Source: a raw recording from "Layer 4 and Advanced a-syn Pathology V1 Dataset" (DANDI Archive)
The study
Alpha-synuclein preformed fibrils, which seed Lewy-like aggregates, were injected into mouse primary visual cortex (V1), and neuronal calcium was later imaged there in vivo. One arm covers layer 4 at 3-6 months, the other advanced pathology at 11-13 months.

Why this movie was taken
It is one of many recordings, a spontaneous activity run 13 months after injection in a live Thy1-jRGECO1a mouse. The file does not say whether this mouse got fibrils or was a control. Two-photon imaging shows jRGECO1a, a red calcium indicator in excitatory neurons that brightens when they fire; it does not label aggregates. Left: fluorescence, fixed contrast. Right: the same field as dF/F above each pixel's 30th percentile in the clip, black 0% to white +20%; fine speckle is noise and embossed edges are tissue motion. The clip is a 59.6 s excerpt (raw frames 882-1481 of 3005, 10 Hz), 150 frames of 0.4 s, each averaging 4 raw frames, with further smoothing in time and space, so fast events are blurred. Frames were rigidly aligned (largest shift 8 px); bleaching was not corrected. No stimulus times are given; scale is not recorded; orientation may be rotated or mirrored.

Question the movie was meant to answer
What spontaneous calcium activity, if any, do excitatory neurons in this field show, and when and where?

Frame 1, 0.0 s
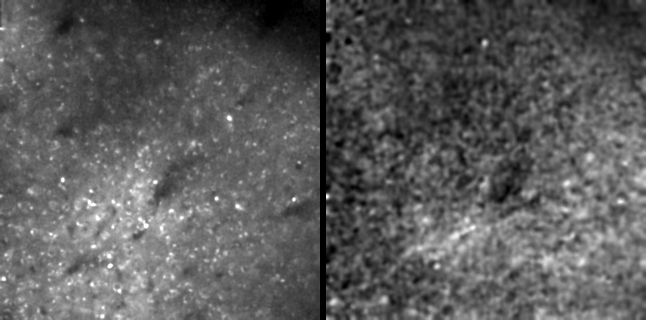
Excitatory neurons of mouse visual cortex, with the dendrites and axons packed between them, fill this field in a living animal. When one of these cells fires, voltage-gated channels admit calcium, which binds jRGECO1a and brightens it; pumps and buffers then clear the calcium, so each burst should appear as a quick rise and slower fall. With no reported stimulus, firing would come from recurrent cortical circuits, thalamic input and shifts in arousal. The study asks whether alpha-synuclein pathology alters such activity, but this animal's treatment is unknown and aggregates are unlabelled, so one clip cannot settle that.

At the start, the tissue shows a diffuse haze of indicator-filled neuropil crossed by dark, elongated gaps, probably blood vessels that exclude the indicator and shadow tissue below. The many compact bright puncta look smaller than most cell bodies; in an old mouse they may be jRGECO1a accumulated in lysosomes or autofluorescent lipofuscin, so their brightness alone does not mean firing. The neuropil is modestly above baseline in a broad zone below and beside the central vessel, which could be shared low-level activity. The streak near that vessel could equally be motion, and no cell body stands out as clearly active yet.

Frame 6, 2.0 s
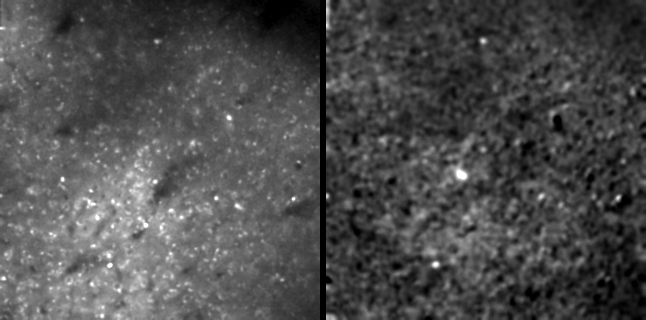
One small structure beside the central vessel has probably begun a calcium transient. It is barely above baseline at 1.2 s, clear by 1.6 s and brighter still at 2.0 s, which fits calcium building up over a short burst of spikes. The rise is compact and has no matching dark edge, so motion is a weaker explanation here. It could be a small cell body or a stretch of dendrite; without a scale I can't tell. A second structure, near the edge of the field, probably fires more briefly: it gains about 9% at 1.2 s and 11% at 1.6 s, as much as the first at that moment, then falls to about 4% by 2.0 s. The patch is about twice as wide as a typical bright punctum, which fits a cell better than a shifted punctum, although puncta lie close by.

Meanwhile the neuropil around and below the vessel falls back, so the surrounding tissue is not joining in. That may be shared input subsiding, but the streak by the vessel fades as several bright puncta gain paired light and dark edges. The tissue is therefore shifting, which favours motion for the streak and leaves the haze's decline ambiguous.

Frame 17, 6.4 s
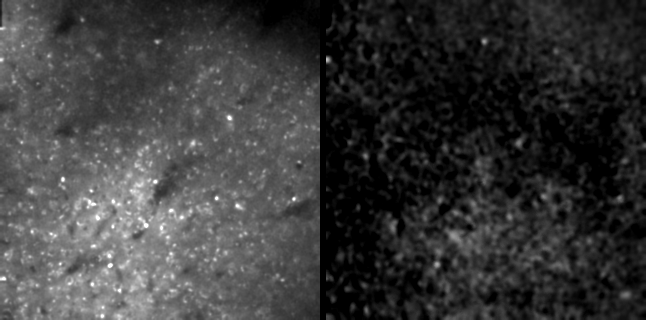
The neuron or dendrite beside the central vessel keeps firing for about three seconds, probably in at least two bursts. Its signal peaks about 24% above baseline at 2.4 s, sags to 14% at 3.2 s and climbs to 25% at 4.0 s, a dip the display's ceiling partly hides. It then drops to a plateau near 7% from 4.8 to 5.6 s. Repeated spikes would keep calcium entering faster than pumps remove it; once firing slowed, clearance could explain the drop. A faint extension at 2.8-3.6 s may be a connected process.

Other small structures join briefly: two lower in the field at 2.8-3.2 s, each up about 9%, and a stronger one on the other side of the vessel at 3.6-4.0 s, up about 14%. Their staggered timing suggests sparse, separate cellular activity.

Between 5.2 and 6.4 s the neuropil dims across the whole field, by about 5% overall and most in the upper left; tissue just below the vessel loses least. The bright puncta keep their brightness and pattern through this fall. A move out of focus should have dimmed them, so a shared drop in neuropil calcium is likelier than movement in depth, although small motion is not excluded.

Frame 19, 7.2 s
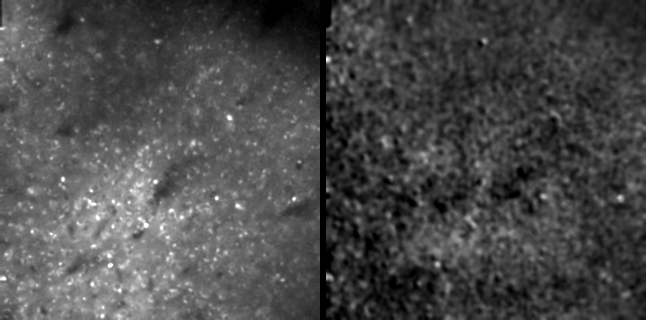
The neuropil recovers together: by 7.2 s every part of the field has brightened, most in the upper left (about 5%) and least at the lower edge (about 1%). The bright puncta do not change in brightness over the dip or the recovery. If jRGECO1a in them is trapped in lysosomes, as in other work, where such puncta respond less to calcium (PMC4846379), they act as a rough reference. A change of focus would alter them, and a change in laser light or blood absorption would scale them with the haze. A calcium rise shared by many axons and dendrites therefore fits best. Neuropil signals in V1 are known to be coherent over at least 200 µm (PMC5519560). Some movement is present too, because puncta gain dark flanks and the aligned image shifts at its corner, but it cannot by itself explain the swing.

Two compact patches left of the vessel may be local activity: both are faint at 6.8 s and clearer at 7.2 s. One lies on a bright punctum and the other rises with the general haze, so both remain tentative. A spot near the right edge also strengthens, but it sits on a bright punctum, where motion alone could produce it.

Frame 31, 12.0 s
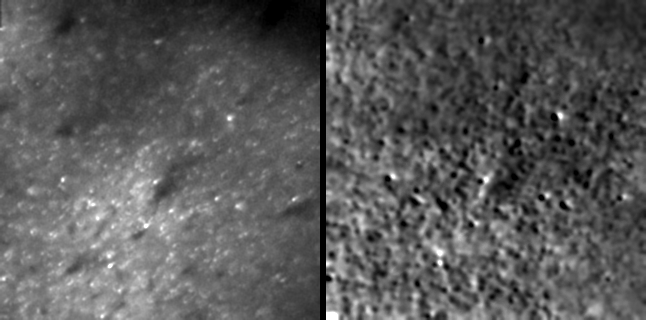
One neuron, or part of its dendrite, probably fires a short burst above and to the left of the central vessel. A compact patch there is about 7% above baseline at 8.8 s, 22-23% at 9.2-9.6 s, 10% at 10.0 s and gone by 10.4 s. It has no dark partner and does not sit on an obvious bright punctum, so a calcium transient fits better than motion. It ends sooner than the earlier sustained event, as expected if fewer spikes left less calcium to clear. A weaker rise of about 9% appears at the same time in the upper left tissue, at 8.8-9.6 s, and may be a second cell; one overlap does not show coordination.

The two tentative patches left of the vessel fade by about 8.8 s without strengthening, and the right-edge spot flickers, so none has become a firm event. The neuropil crests at about 7.6 and 9.6 s and dips between, broadly across the field and with steady puncta, so these are more likely shared calcium swings than changes of focus.

From 11.6 to 12.0 s the brain does move: puncta smear into diagonal streaks, lose about a quarter of their brightness and gain light and dark flanks. The animal may have moved, but any accompanying firing is hard to separate from blur here.

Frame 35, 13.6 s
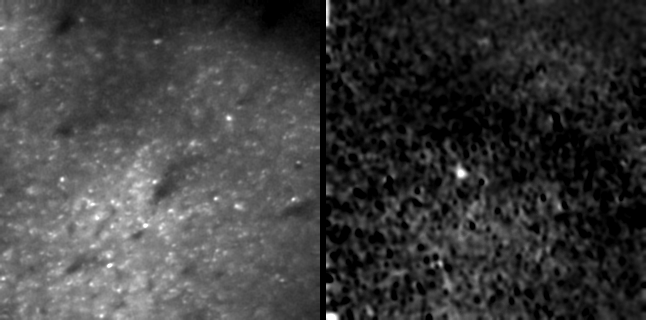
The structure just left of the central vessel that fired at about 1.2-4.4 s fires again: the new signal lies on the same spot, so it is almost certainly the same neuron or stretch of dendrite. It is near baseline at 12.0 s, up about 16% at 12.4 s, 35% at 12.8 s and 34% at 13.2 s, and has halved by 13.6 s. It stays bright while the surrounding tissue dims and has no dark partner, so motion alone is a poor explanation. The smaller patch at 13.6 s fits clearance after firing slows.

A second structure above the vessel peaks at 12.8 s, up about 15%, is weaker at 13.2 s and gone by 13.6 s, probably a briefer burst. The two overlap, so they may share an input, but two cells during movement are weak evidence for coordination.

The neuropil is raised at 12.4-12.8 s, while the puncta are smeared and have lost about a quarter of their brightness. Scattered light from blurred puncta probably adds to that haze. The haze then falls by about 7% by 13.6 s, yet the puncta are still blurred and no brighter, so refocusing does not explain the fall; decay of a shared, perhaps arousal-linked, calcium rise may contribute.

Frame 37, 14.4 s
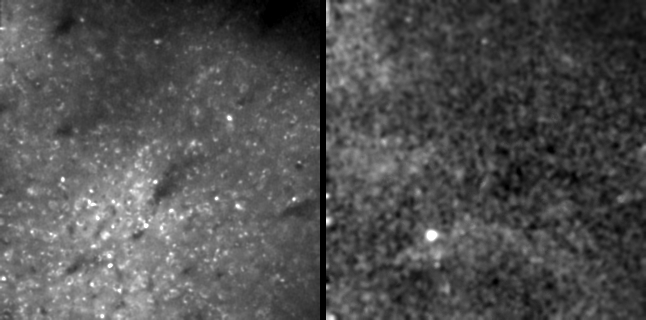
A different neuron, or a compact piece of its dendrite, starts to fire below and to the left of the central vessel just as the earlier one stops. The new site is at baseline at 13.6 s, up about 10% at 14.0 s and 21% at 14.4 s, as expected if a burst lets calcium in faster than pumps clear it. It is round, has no dark partner and peaks as the puncta sharpen and the tissue settles, so motion is an unlikely cause.

The neuron beside the vessel fades to a faint remnant at 14.0 s and is nearly lost by 14.4 s. It falls while the background recovers, which strengthens the reading of calcium clearance. The near handover may be chance; one pair shows no connection.

The neuropil rebounds by about 3%, most strongly in the upper left, where it gains up to 7%. The puncta are nearly back to full brightness by 14.0 s, whereas the haze rises mainly between 14.0 and 14.4 s. The rebound therefore comes after most of the refocusing, and a shared calcium rise is at least as likely a cause.

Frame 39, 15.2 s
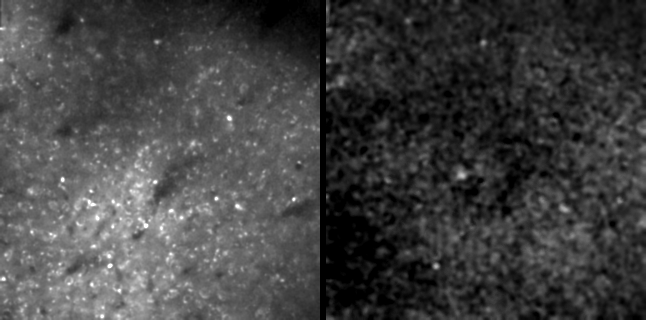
The neuron, or piece of dendrite, below and to the left of the central vessel has probably stopped firing and is clearing its calcium. Its signal is about 13% above baseline at 14.8 s and no longer distinguishable at 15.2 s, so this burst was brief, about a second long with the rise. Measured against its immediate surroundings the fall remains, so the background drop does not cause it.

The structure just left of the vessel starts to rise again at 15.2 s, on the spot that fired at 12.4-13.6 s, so it is very probably the same neuron. It is up about 10% while the tissue around it dims, which favours calcium entry, although one moderate frame leaves it tentative. The small spot lower down persists throughout and sits on a bright punctum, so it is weaker evidence of firing.

The neuropil dims most at the upper and lower left, by 5-6%, and hardly at all on the right. The puncta are nearly unchanged and stay sharp. That argues against a general loss of focus; a shared fall in neuropil calcium that is stronger on one side fits better.

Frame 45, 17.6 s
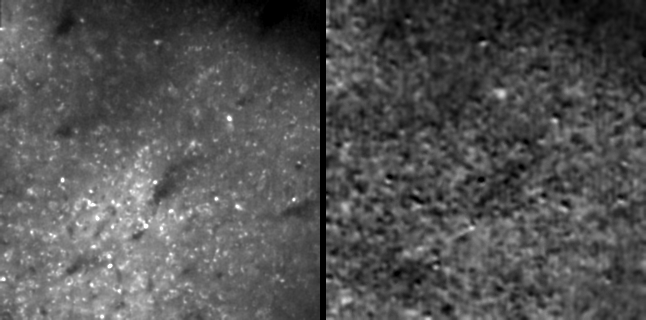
The neuron, or piece of dendrite, left of the central vessel is firing again: the tentative signal at 15.2 s grows into a firm transient. It reaches about 25% above baseline at 15.6 s and 23% at 16.0 s, falls to 11% by 16.4 s and is nearly lost by 16.8 s, as expected if a burst lets calcium in and pumps then clear it. It stays compact with no dark partner. It lies on the spot active at 1.2-4.4 s and 12.4-13.6 s, so this one structure accounts for three episodes so far.

As it fades, the structure above the vessel that fired at 12.8 s also becomes active again: its patch is faint at 16.8 s, about 14% above baseline at 17.2 s and still 11% at 17.6 s. Its recurrence on the same spot, this time in sharp tissue, makes a real neuron more likely than motion. Activity remains sparse and staggered.

The neuropil brightens evenly across the field, by about 4% between 16.4 and 17.6 s. The puncta shift sideways slightly, which gives them paired light and dark edges, but they keep their brightness. A shared calcium rise is therefore likelier than movement in depth. A thin streak below the vessel strengthens with the sideways shift, so it is weak evidence of a firing neurite.

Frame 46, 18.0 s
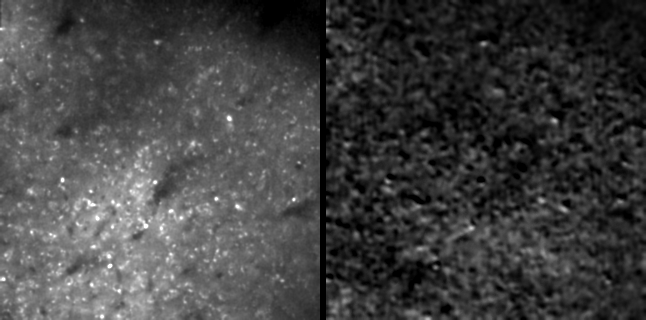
The neuron, or piece of dendrite, well above the central vessel has probably stopped firing and is clearing its calcium. Its signal falls from about 11% to 4% above its surroundings between 17.6 and 18.0 s, so calcium clearance contributes beyond the general dimming. No new structure clearly begins firing, leaving activity sparse.

The neuropil drops by 3-4% almost equally across the field within one frame, reversing most of the preceding rise. The paired light and dark edges on the puncta persist, so the sideways displacement has not resolved and cannot by itself explain the drop. The puncta do not dim with the haze, so there is little sign of a shift in depth either. Decay of a shared neuropil calcium rise is the better explanation. The thin streak below the vessel outlasts the drop, but so do the motion-edged puncta, so it still is not convincing neurite activity.

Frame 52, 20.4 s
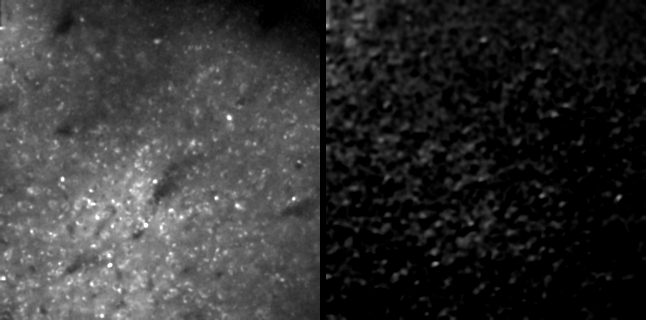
No neuron or dendrite starts a convincing burst over these 2.4 s, so the run of staggered transients from 12.4 to about 18 s has given way to a quiet spell, at least among events strong enough to detect here. A few compact patches left of and below the vessel brighten at 18.8 s by only about 4% and do not build. Two lie on the sites active at 14.4 and 16 s, so a few spikes there are possible. The spots that persist sit on bright puncta, several with dark flanks, so they do not show firing. The thin streak below the vessel vanishes by 18.4 s and a streak returns nearby at a different angle at 19.2 s, which argues further against an active neurite.

The neuropil dims at 18.4 s, recovers by about 19.2 s, then loses 3-4% by 20.4 s, by nearly the same amount everywhere; the upper left looks spared only because it started higher above baseline. Puncta stay sharp, so tilt or drift in depth is not needed to explain this. Another shared fall in neuropil calcium fits, perhaps on top of slow bleaching.

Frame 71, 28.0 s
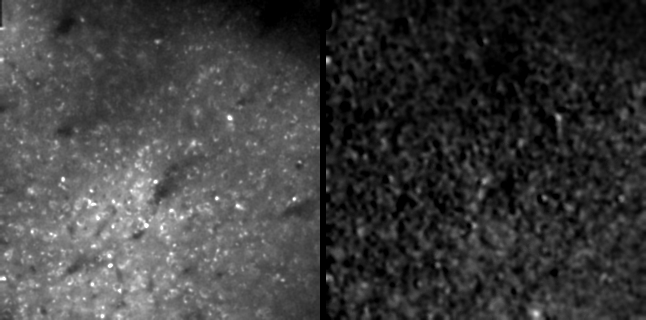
Excitatory neurons remain mostly quiet, with only weak, brief calcium rises between 20.4 and 28.0 s. The clearest is a compact patch in the lower right tissue, just below the dark vessel-like gap: it starts at about 26.0 s, is up 8% at 26.4 s and 7% at 26.8 s, and is gone by 27.2 s. It is about twice as wide as the puncta, has no dark partner and rises against a falling background, so a short burst in a small number of spikes is likely. Another patch at the lower edge climbs from 27.6 s to about 10% at 28.0 s; it is so near the border that it stays tentative. A rise of about 7% in the upper left tissue at 21.2 s lies on bright puncta during a sideways shift, so it is weaker evidence. Paired spots right of the vessel come and go on bright puncta, and a short streak at 26.8-28.0 s starts at a bright punctum, so displacement explains them better than firing.

The neuropil crests at about 22.4, 26.0 and 28.0-28.4 s. These swings are broad and the puncta keep their brightness, so shared calcium is likelier than tissue tilt, although small shifts continue and slow bleaching lowers the whole field.

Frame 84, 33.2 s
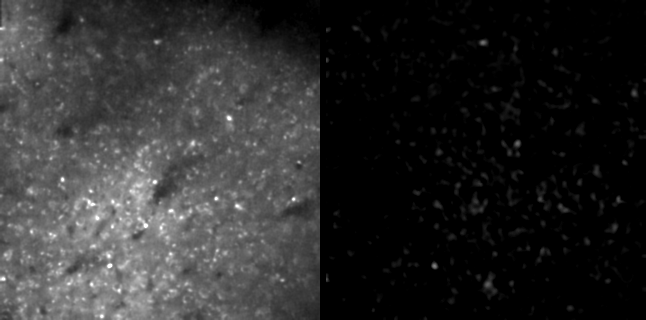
The lull ends as a neuron below the central vessel, near the lower edge of the field, fires the strongest burst so far. Its signal is up about 8% at 30.4 s, 28% at 30.8 s and 46% at 31.6 s, then falls to 30% at 32.4 s, 16% at 32.8 s and about 5% at 33.2 s. Thin extensions leave a triangular core, so this is probably a pyramidal cell body with the bases of its dendrites. By 32.4 s the extensions are gone and the core is smaller and rounder. Thin dendrites generally clear calcium faster than cell bodies because they have more membrane per volume.

Other cells are briefly active. The structure near the left edge that rose at 1.2-1.6 s does so again at 30.0-30.8 s, up about 11%, although sideways motion then makes it less certain. The neuron left of the vessel fires weakly once more on its old spot, up about 11% at 32.4 s and gone by 33.2 s. The lower-edge patch from 28.0 s fades gradually to about 29 s, as a small transient would.

The neuropil's bright side shifts, then tissue dims by about 2% by 33.2 s. Puncta hold their brightness, so a shared fall in calcium is likelier than defocus.

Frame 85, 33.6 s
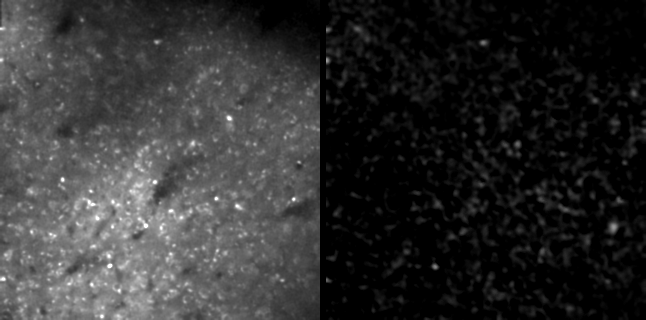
The neuron, or compact piece of dendrite, in the lower right tissue that rose at 26.4-26.8 s has probably begun another calcium rise, on the same spot just below the dark vessel-like gap. Its patch is up about 6% at 33.2 s and 11% and rounder at 33.6 s, as expected if the first spikes of a burst let calcium in. It gains more than its neighbours, has no obvious dark partner and does not sit on a bright punctum, so motion is a weaker explanation. Recurrence on one spot also favours a real cell, although the signal is still moderate.

The neuron near the lower edge loses its remnant over the same step. The haze around it does not dim further, which supports calcium clearance after its burst.

The neuropil recovers by 1-2% in all parts of the field; the lower left looks darker only because it remains below baseline. The puncta are sharp and no dimmer, so a weak shared calcium rise could account for this, and movement in depth is not required.

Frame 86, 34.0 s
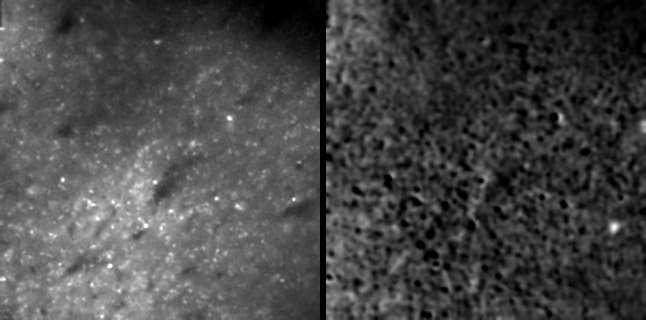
The neuron, or piece of dendrite, in the lower right tissue is very probably firing: its patch, first faint at 33.2 s, now reaches about the display's ceiling and stays compact. Part of this gain is the general background rise, but the patch stands well above its surroundings while most puncta darken, so continued calcium entry during a burst fits best. A second bright patch appears at the right edge, but one frame at the border leaves it tentative. The crescent on the brightest punctum has a dark partner and reflects displacement.

The neuropil brightens almost everywhere within one frame, yet the puncta drop below their baseline and the narrow dark gaps at the lower left partly fill in. A shared calcium rise alone would not dim the puncta; brain movement that blurs or defocuses them, spreading their light into neighbouring tissue, explains both. An arousal-linked calcium rise could still add to the haze, but cannot be separated from movement here.

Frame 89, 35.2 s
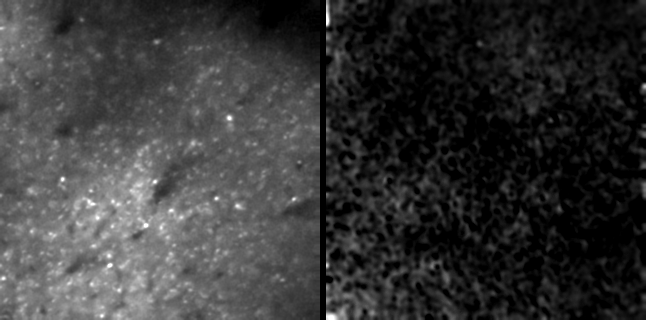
The neuron, or piece of dendrite, in the lower right tissue has probably stopped firing and cleared most of its calcium. Its signal is strong at 34.0 s, only a faint trace at 34.4 s and gone by 34.8 s. The surrounding haze has not yet dimmed when most of the loss occurs, so a background drop cannot explain it. Movement at 34.4 s may have exaggerated the speed by shifting the structure partly out of focus. No new compact structure begins a convincing transient, so activity stays sparse.

The possible event at the right edge now looks doubtful, because bright fragments appear at several points along that border as the aligned image shifts.

The neuropil is still raised at 34.4 s, when puncta smear and show strong light and dark flanks, then dims in two steps to 35.2 s as they sharpen. That reversal supports brain movement and defocus as the main cause of the preceding brightening. Decay of a weak arousal-linked calcium rise could add to the fall.

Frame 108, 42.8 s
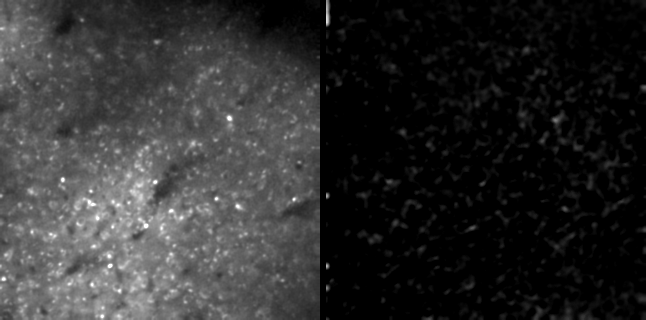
Excitatory neurons show only weak, scattered calcium rises between 35.2 and 42.8 s. The lower right neuron that fired at about 34 s rises again on exactly the same spot, up about 7% at 38.8-39.2 s and gone by 39.6 s, probably a burst of fewer spikes. A different compact patch, lower in the field and nearer its middle, is up about 7% at 40.8-41.2 s and gone by 42.0 s, when puncta are sharp; it is also likely to be a small transient. A faint patch toward the lower edge at 39.2 s, close to one seen at 36.4-36.8 s, stays tentative. The recurring spot right of the central vessel sits on the brightest punctum, and the short streak below the vessel at 42.8 s begins near another, so neither shows firing.

A second movement blurs the tissue at 35.6-36.4 s: puncta lose up to about 38% of their brightness and regain it by 37 s, so firing could have been missed. The neuropil rise to 37.6 s overlaps with that refocusing and is ambiguous. Its later fall of about 3% by 38.4 s comes with only a small change in the puncta, so decay of a shared calcium rise may contribute. By 41.6-42.8 s the haze is low and steadier.

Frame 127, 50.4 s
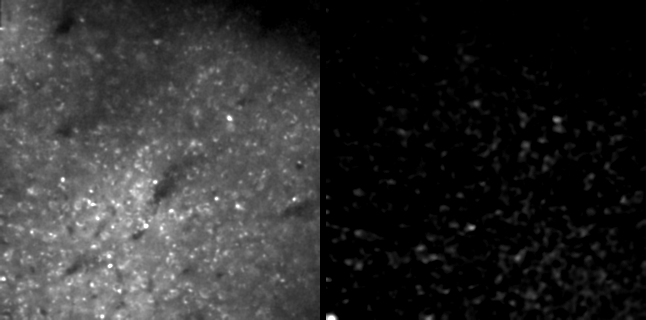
Three compact structures become active, one of them firmly. A patch well left of the central vessel is up about 10% at 43.6 s and 11% at 44.0 s. A second, in the upper left tissue, follows: 10% at 44.0 s, a peak of 20% at 44.4 s, 12% at 44.8 s and nearly gone by 45.2 s. It lies where a weaker rise appeared at 9.2 s, so it may be the same cell. The two overlap but peak one frame apart, which is weak evidence for coordination. At 47.6-48.0 s the neuron just left of the vessel is up 10% and then 7%, on the spot that fired at about 1-4, 13, 16 and 32 s, so it is very probably that cell again, with a smaller burst. The 50.4 s spots right of and below the vessel lie on bright puncta and are not convincing firing.

The neuropil crests at 44.0, 46.4, 48.0 and 50.0 s and dips by about 4-5% between, across the whole field although its brightest side changes. Puncta vary by only 2-3% over these swings, so shared calcium in axons and dendrites, repeating about every 2 s, fits better than movement in depth. In other work such neuropil signals track the local field potential under anaesthesia (PMC9950142); the brain state here is unknown.

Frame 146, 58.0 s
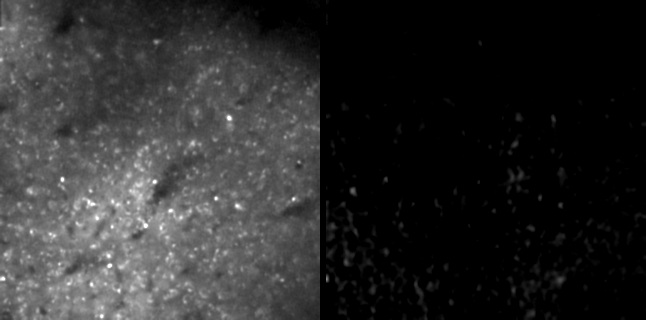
A few excitatory neurons show weak calcium rises over these 7.6 s, none building into a strong burst. The structure in the far-left tissue that rose at about 1.6 and 30.4 s appears again on the same spot: it is up about 6% at 52.8 s, 10% at 53.2 s and 7% at 53.6 s, gone by 54.4 s, then up about 8% at 56.0-56.4 s. The first of these is round and outlasts the fall in the surrounding haze, so a small burst is likely; the second comes with a sideways shift of neighbouring puncta and is tentative. A lower patch near the left edge at 51.6 s, up about 7%, also stays tentative, as does a faint rise in the upper left at 51.2-51.6 s where a firm event occurred at 44.4 s. The recurring spot below the central vessel sits on a bright punctum, and the many small slanted spots at 56.8 s look like shifted puncta, so neither shows firing.

The neuropil still swings, with crests near 52.0 and 56.4 s and a low point at 55.2-55.6 s. Puncta hold steady, so shared calcium remains the better explanation. By now slow loss of fluorescence holds most tissue below the clip's baseline, so weak activity is easier to miss.

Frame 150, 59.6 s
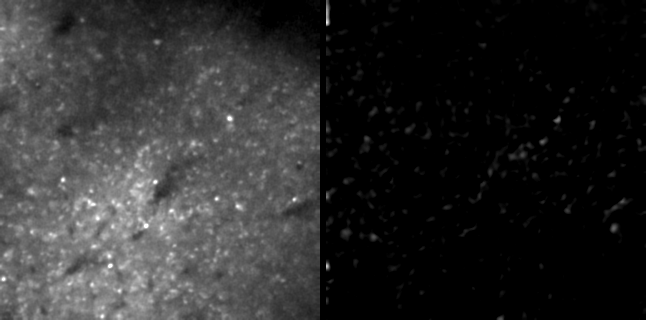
The neuron, or compact piece of its dendrite, in the lower right tissue is probably starting to fire as the clip ends. Its round patch is up about 4% at 58.8 s, 7% at 59.2 s and 10% at 59.6 s while the surrounding haze dims, which favours calcium entry over a background rise. It lies on the spot active at about 26.4, 34.0 and 38.8 s, so this is very probably the same cell, though its signal is still weak. Farther down, another patch grows to about 9% at 58.4 s, then fades and is gone by 59.2 s, perhaps a small burst, but the haze around it rises and falls too.

The haze falls by 2-3% in the lower tissue and hardly changes above, so the raised zone seems to move upward. Thin streaks outline the central vessel and the right-edge gap at 59.6 s and the puncta have dimmed slightly, which suggests displacement or a change in focus rather than active neurites. The excerpt therefore ends as it ran at the cellular scale: sparse, staggered transients, several from cells that had fired before.

